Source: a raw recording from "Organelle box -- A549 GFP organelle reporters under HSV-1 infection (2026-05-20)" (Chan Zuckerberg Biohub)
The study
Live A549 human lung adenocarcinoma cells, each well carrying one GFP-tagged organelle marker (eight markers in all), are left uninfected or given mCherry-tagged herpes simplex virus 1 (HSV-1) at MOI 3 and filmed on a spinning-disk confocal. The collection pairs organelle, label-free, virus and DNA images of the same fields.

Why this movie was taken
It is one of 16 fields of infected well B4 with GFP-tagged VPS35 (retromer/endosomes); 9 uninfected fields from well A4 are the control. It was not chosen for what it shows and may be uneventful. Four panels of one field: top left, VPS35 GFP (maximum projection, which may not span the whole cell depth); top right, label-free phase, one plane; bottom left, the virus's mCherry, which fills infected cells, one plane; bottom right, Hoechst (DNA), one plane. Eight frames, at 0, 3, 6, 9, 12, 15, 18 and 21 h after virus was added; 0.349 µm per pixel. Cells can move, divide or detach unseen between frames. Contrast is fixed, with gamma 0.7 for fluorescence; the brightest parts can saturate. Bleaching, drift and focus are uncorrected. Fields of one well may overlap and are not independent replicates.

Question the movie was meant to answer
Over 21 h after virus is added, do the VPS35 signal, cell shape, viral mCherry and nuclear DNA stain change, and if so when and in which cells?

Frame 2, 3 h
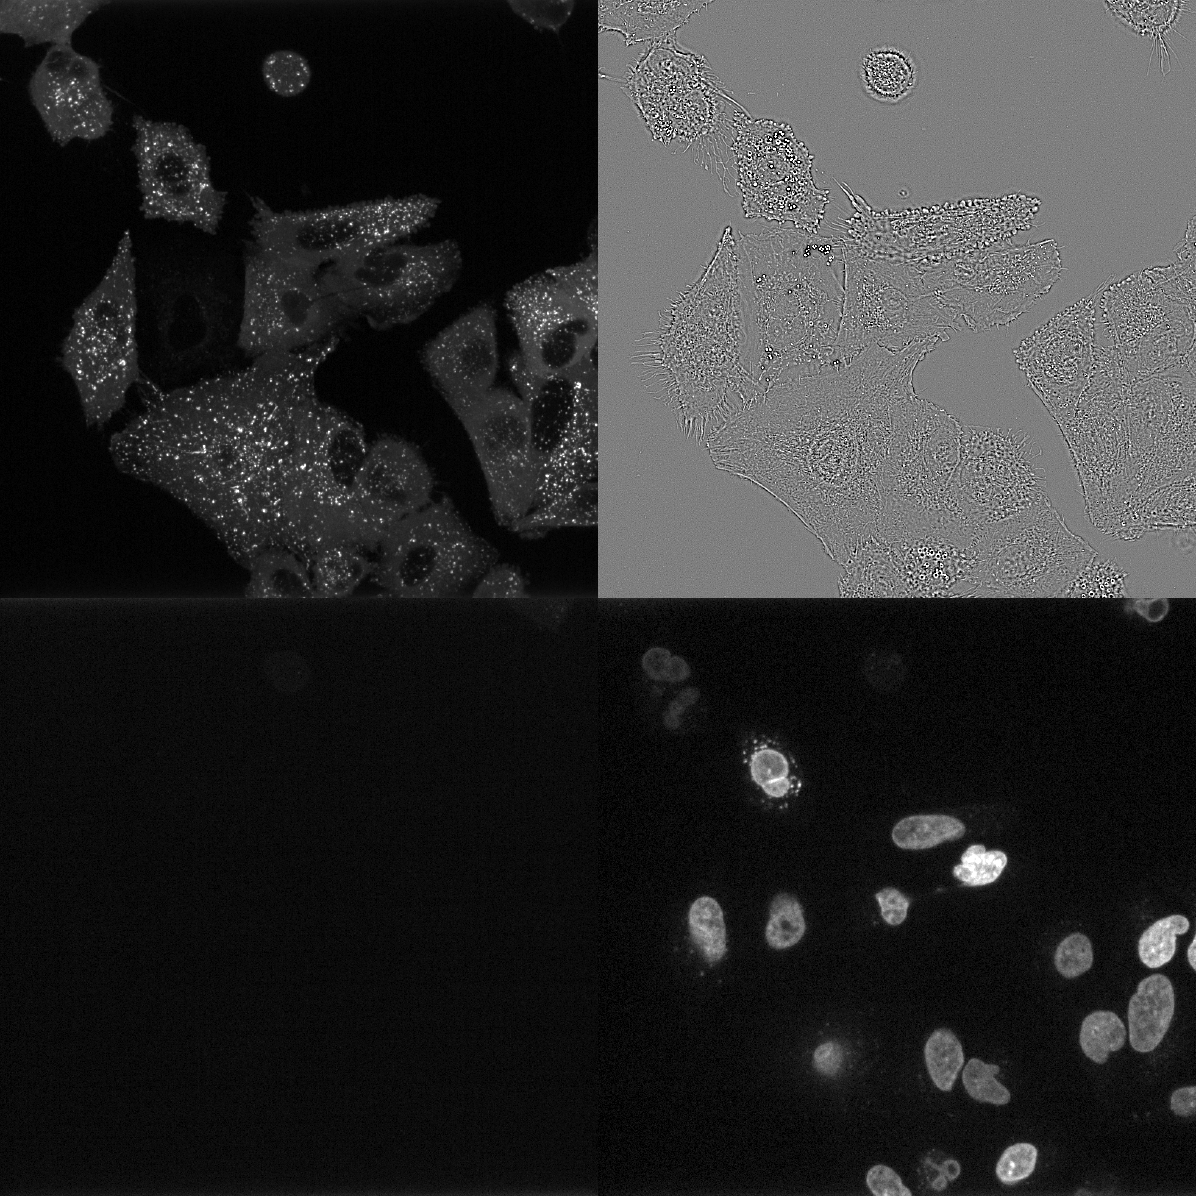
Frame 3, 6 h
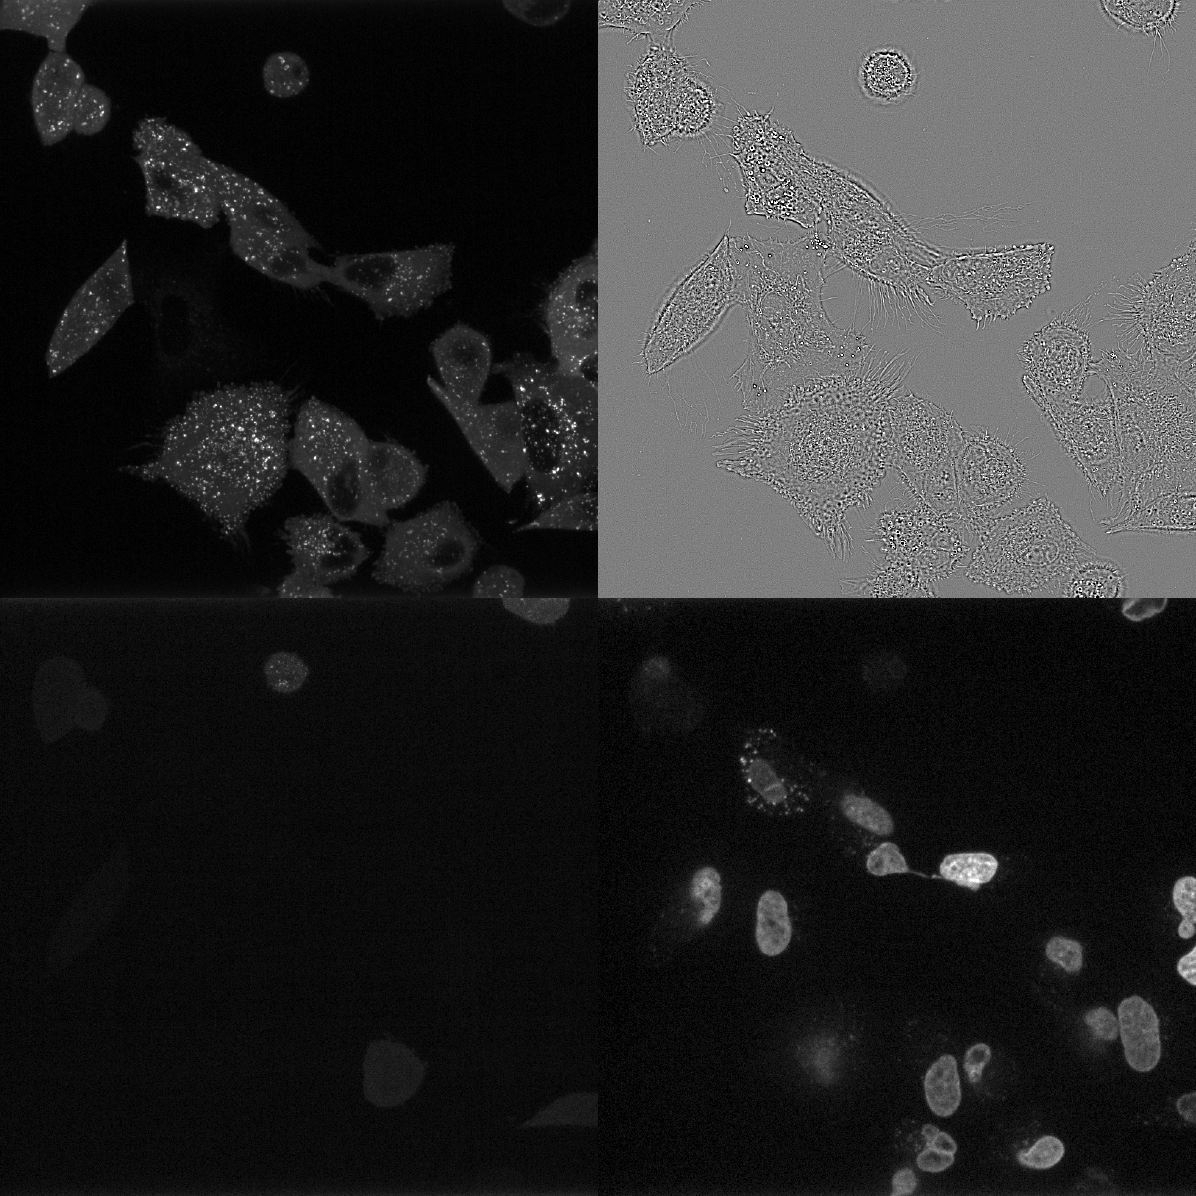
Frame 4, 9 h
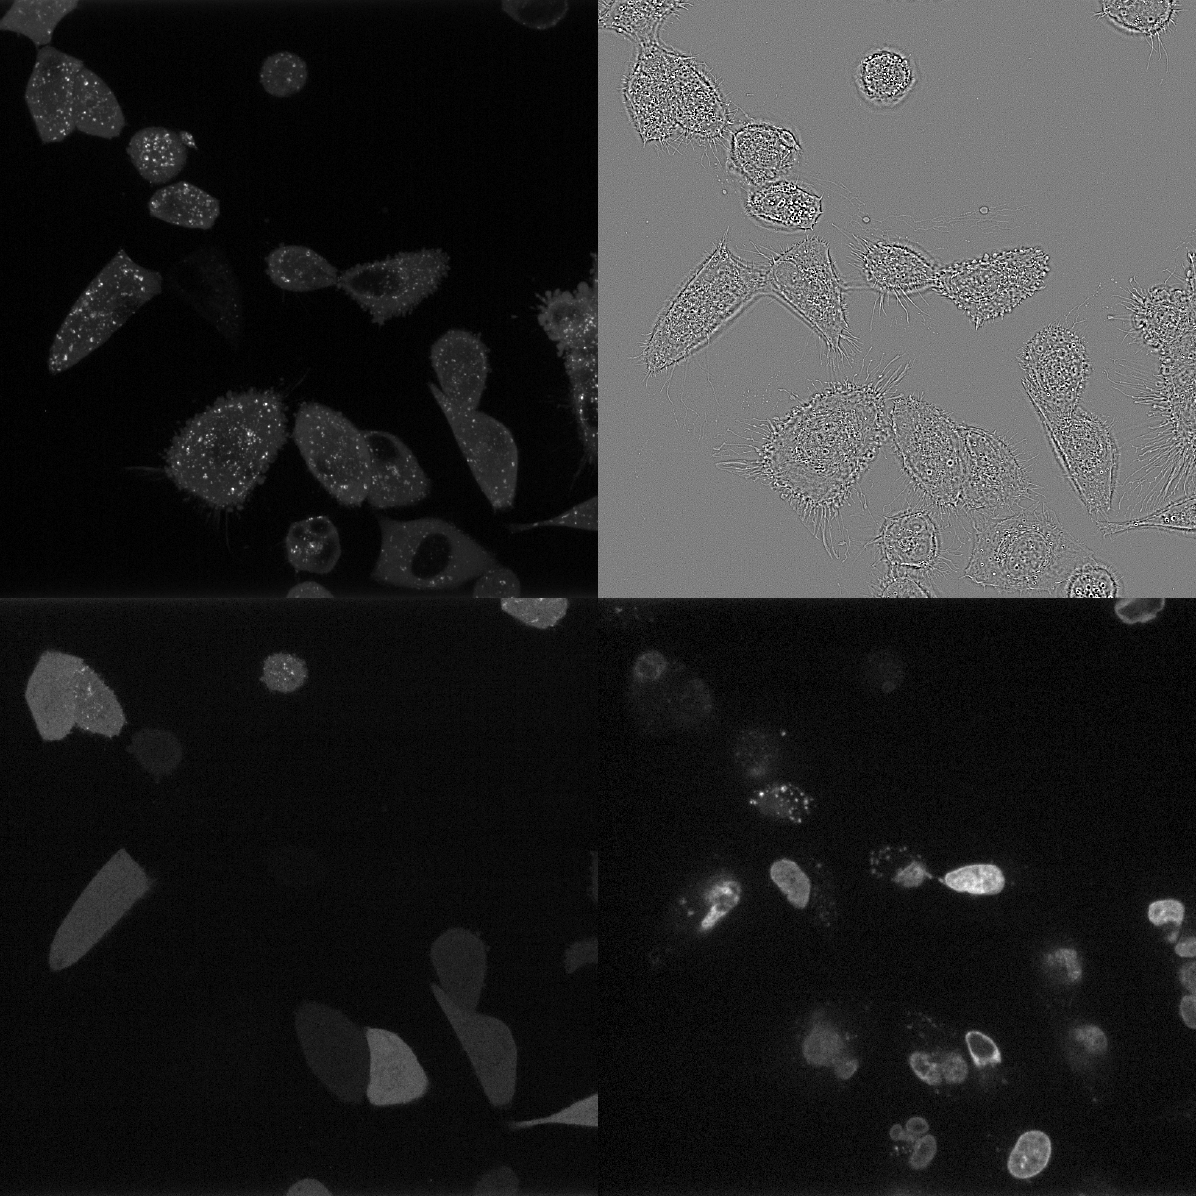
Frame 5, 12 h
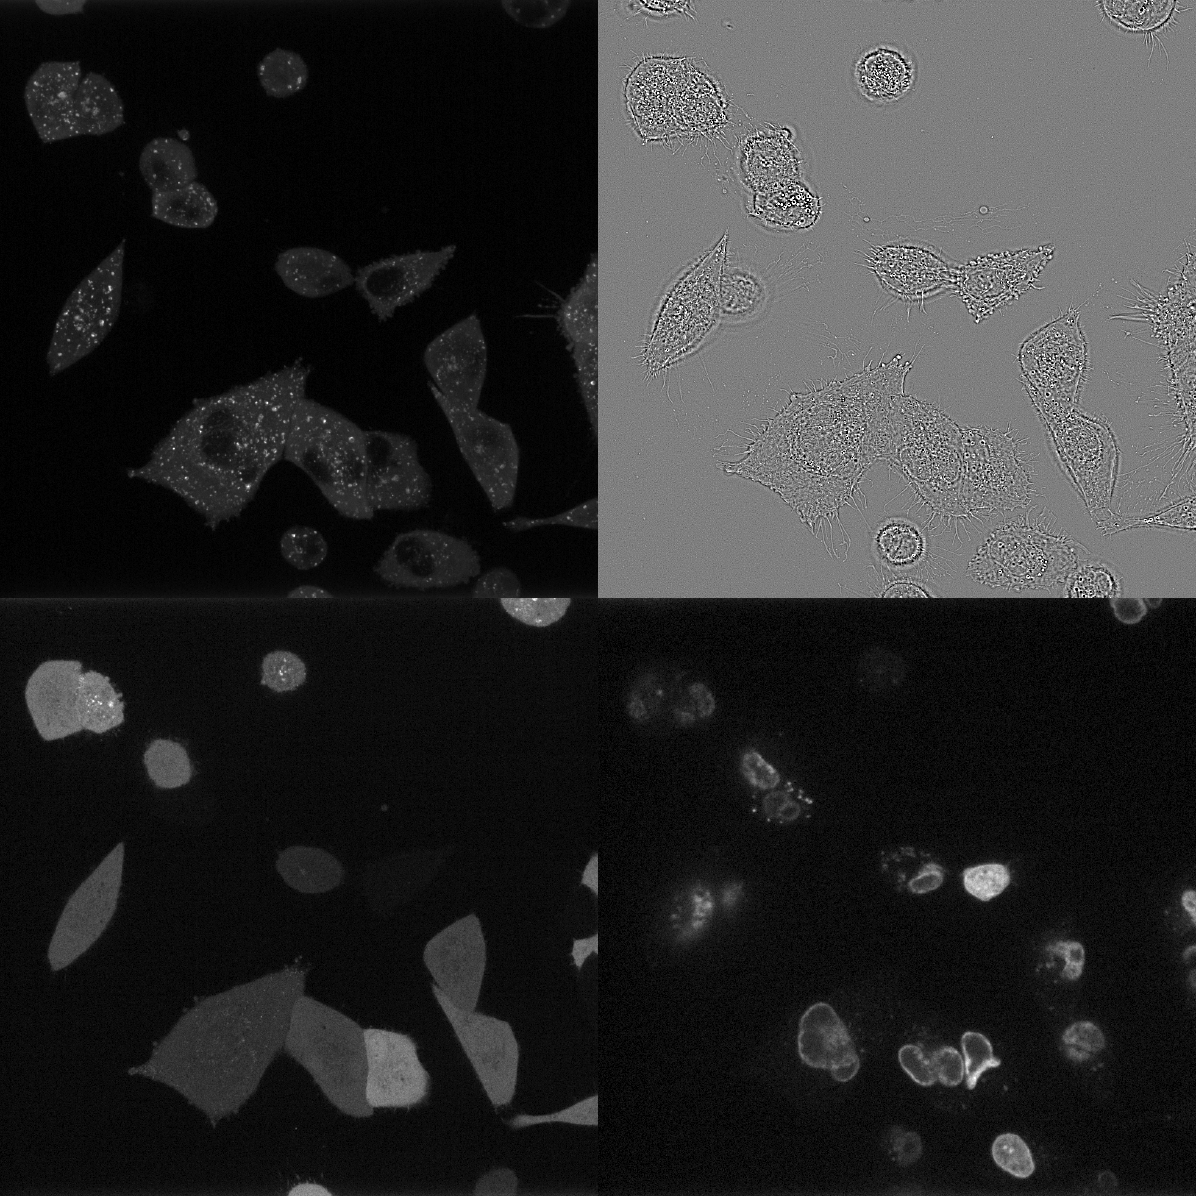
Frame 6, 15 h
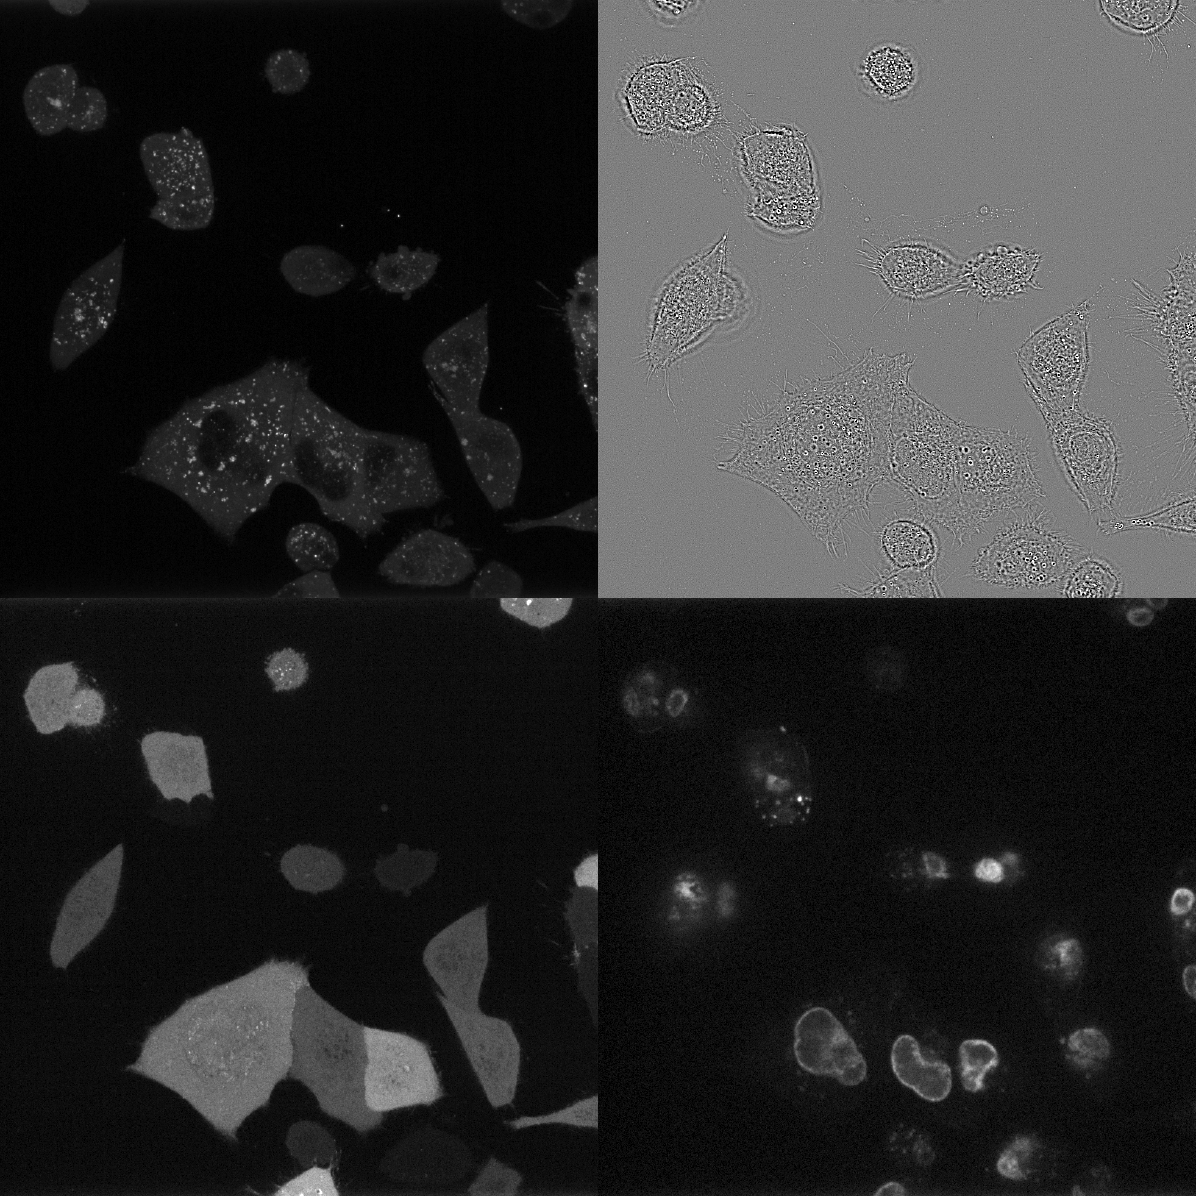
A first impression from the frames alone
Contraction precedes viral reporter and then reverses as mCherry accumulates in some cells. Seen: most cells contract within 3-9 h whether or not they have mCherry. Three of them later re-spread: the large cell as it turns positive (9-12 h), the upper compact cell as its mCherry is high (12-15 h), and the bridged partner as its mCherry rises (15-18 h). The low-GFP cell stays round and becomes positive only faintly at 21 h. Known: HSV-1 cytopathic effect is usually described as progressive rounding. Inference: there may be two phases, an early contraction set off by inoculum, entry or paracrine signals, and a later relaxation permitted or driven by viral expression. Ordinary recovery from handling stress would give the same sequence.

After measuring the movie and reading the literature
A few herpes-infected cells shrink, then spread again
After herpes simplex virus is added, lung cells pull in before most show the virus's red marker; later a few flatten out again (8 of 24 red-marker-positive cells or cell groups grew by a quarter or more, only 3 of 24 still that large at 21 h), and whether the virus causes this is untested.

Whether the virus causes any of this cannot be tested here: there is one infected well, three-hour sampling, and no inactivated-virus or mock-inoculum condition described.

What is seen first is a contraction. In the main field GFP-covered area halves between 0 and 9 h (0.505 to 0.246) while viral mCherry reaches only 9% of the field. The same early fall occurs in 4 of 4 infected fields and 0 of 2 uninfected fields, which expand steadily. It is tied to the infected well, not to imaging.

The reversal holds for a few cells. Of the three named, the large cell is convincing: about 1400 um2 at 9 h without mCherry, then about 2700 by 21 h as mCherry climbs, with flattening in phase. The upper compact cell doubles its outline, but its neighbour's visible area shrinks and the pair gains only 1.23-fold. The bridged pair gains 1.12-fold, mostly a change of shape. The low-GFP cell rounds and stays round.

Pooling touching cells over four fields, 8 of 24 reporter-positive units gain at least 1.25-fold, 14 gain less than 1.15-fold, and 3 remain at least 1.25-fold above their trough at 21 h. Since five of the eight start at their trough at 6 h, a traced fall and rise is shown in at most three. Field-wide, the rebound is small and mostly lost again.

Timing against viral expression is inconclusive. Troughs fall before onset in 6, with it in 10 and after it in 1 of 17 re-spreading cells, but the correlation loses significance without cells censored at 6 h (rho 0.51, p=0.14, n=10). Time since onset explains 11% of area change against 5% when shuffled (p=0.009), a figure that includes contraction and late decline. Against a viral drive, gain is unrelated to onset or final brightness (p=0.22, 0.20), many bright cells only shrink, and the one never-positive traced cell also recovers 1.23-fold. Freed space, crawling or shape fluctuation explains as much.

Projection limits matter: GFP area is an outline from a partial-depth projection, single-plane mCherry depends on focus, and touching-cell borders depend on mCherry. Phase makes this unlikely for the large cell only. The outlines of B_4_8 were not checked on an overlay.

No paper accompanies the data. The nearest opened work, PMC6249643, cites early rounding and late flattening for vaccinia and reports no HSV volume oscillation. PMC5215335 supplies a possible adhesion-stabilising viral complex, untested here. What is left as new is a similar sequence in a few HSV-1-infected A549 cells. Faster filming with mock and inactivated inoculum would decide it.

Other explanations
1. Re-spreading unrelated to reporter (space freed by retracting neighbours, crawling or overlap, ordinary shape fluctuation). For: gain is unrelated to onset time (rho 0.21, p=0.22) and to final mCherry (rho 0.22, p=0.20); the only traced cell that never turns detectably positive (n in B_4_1, 1 of 1) contracts 1281 to 766 and regains to 946 (x1.23), interior within 0.5 grey levels of local background from 9 h; the upper cell gains as its neighbour's visible area shrinks. Against: median change turns positive near onset (+0.055 and +0.014 in log area at 0 and +3 h), negative after, a small effect. About 0.45.
2. Recovery from handling or inoculum stress. Against: controls expand from 0 h with no dip, and contraction lasts to 9 h. Not excluded: the record names no mock inoculum. About 0.15.
3. Cell fusion enlarging outlines. Two cells in B_4_1 become one two-nucleus outline at 9 h with summed area unchanged (1667, 1668). Not tested for the large cell, whose nucleus looks lobed at 12 h. About 0.1.
4. Artefact of projection, segmentation or display. GFP is a maximum projection of limited depth, so area is an outline, not adhesion; a rounded cell's upper part may lie outside it. GFP dimming would hide re-spreading, not create it; mCherry glow does not enter the GFP mask, but mCherry sets borders between touching cells. Single-plane mCherry varies with thickness and focus, so onset is approximate. About 0.05 for the large cell (phase agrees); a substantial risk for the bridged partner.

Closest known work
NEAREST: PMC6249643 (opened, passages): live HSV-1, vaccinia and rhinovirus infection by holo-tomography. Same: live HSV-1 cell shape with a reporter virus; it cites earlier work on vaccinia cells rounding early and flattening late, the same sequence as here. Differs: HeLa, MOI 10, HSV-1 images at 0 and then from 8 h; volume oscillation for vaccinia but not HSV; no HSV re-spreading in the passages read. Left as possibly new: a similar sequence in a few HSV-1-infected A549 cells.
PMC5215335 (opened): HSV-1 pUL7-pUL51 sits at focal adhesions and mutants lacking it round up faster, a possible brake on rounding. Differs: fixed fibroblasts at 8 and 16 h, no reversal.
PMC6070287 (opened, passages): single-cell shutoff then recovery of translation in HSV. Differs: translation, not shape; shut-off cells look morphologically normal, which speaks against it as the cause of contraction.
PMC8500954 (abstract opening only, a check, not opened): cytoskeletal changes in HSV-1-infected trabecular cells.

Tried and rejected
First watershed cut cells wrongly and was replaced. In the second, some outlines were bad and left out (other4 'l', other2 I1, I1b and i2). The outline overlay of B_4_8 (other2) was saved but not viewed; its cells were checked only against a check, so i3, ra+rb, E and r1 are less secure. Pooling touching cells cut the share of re-spreaders from 17/36 to 8/24. Large-cell component areas at thresholds 8 and 22 and at 18-21 h were discarded because objects merged. Interval mCherry gain against area gain (rho 0.44) was not relied on: intervals are not independent and both fall with time. Areas before 6 h were not traced per cell.

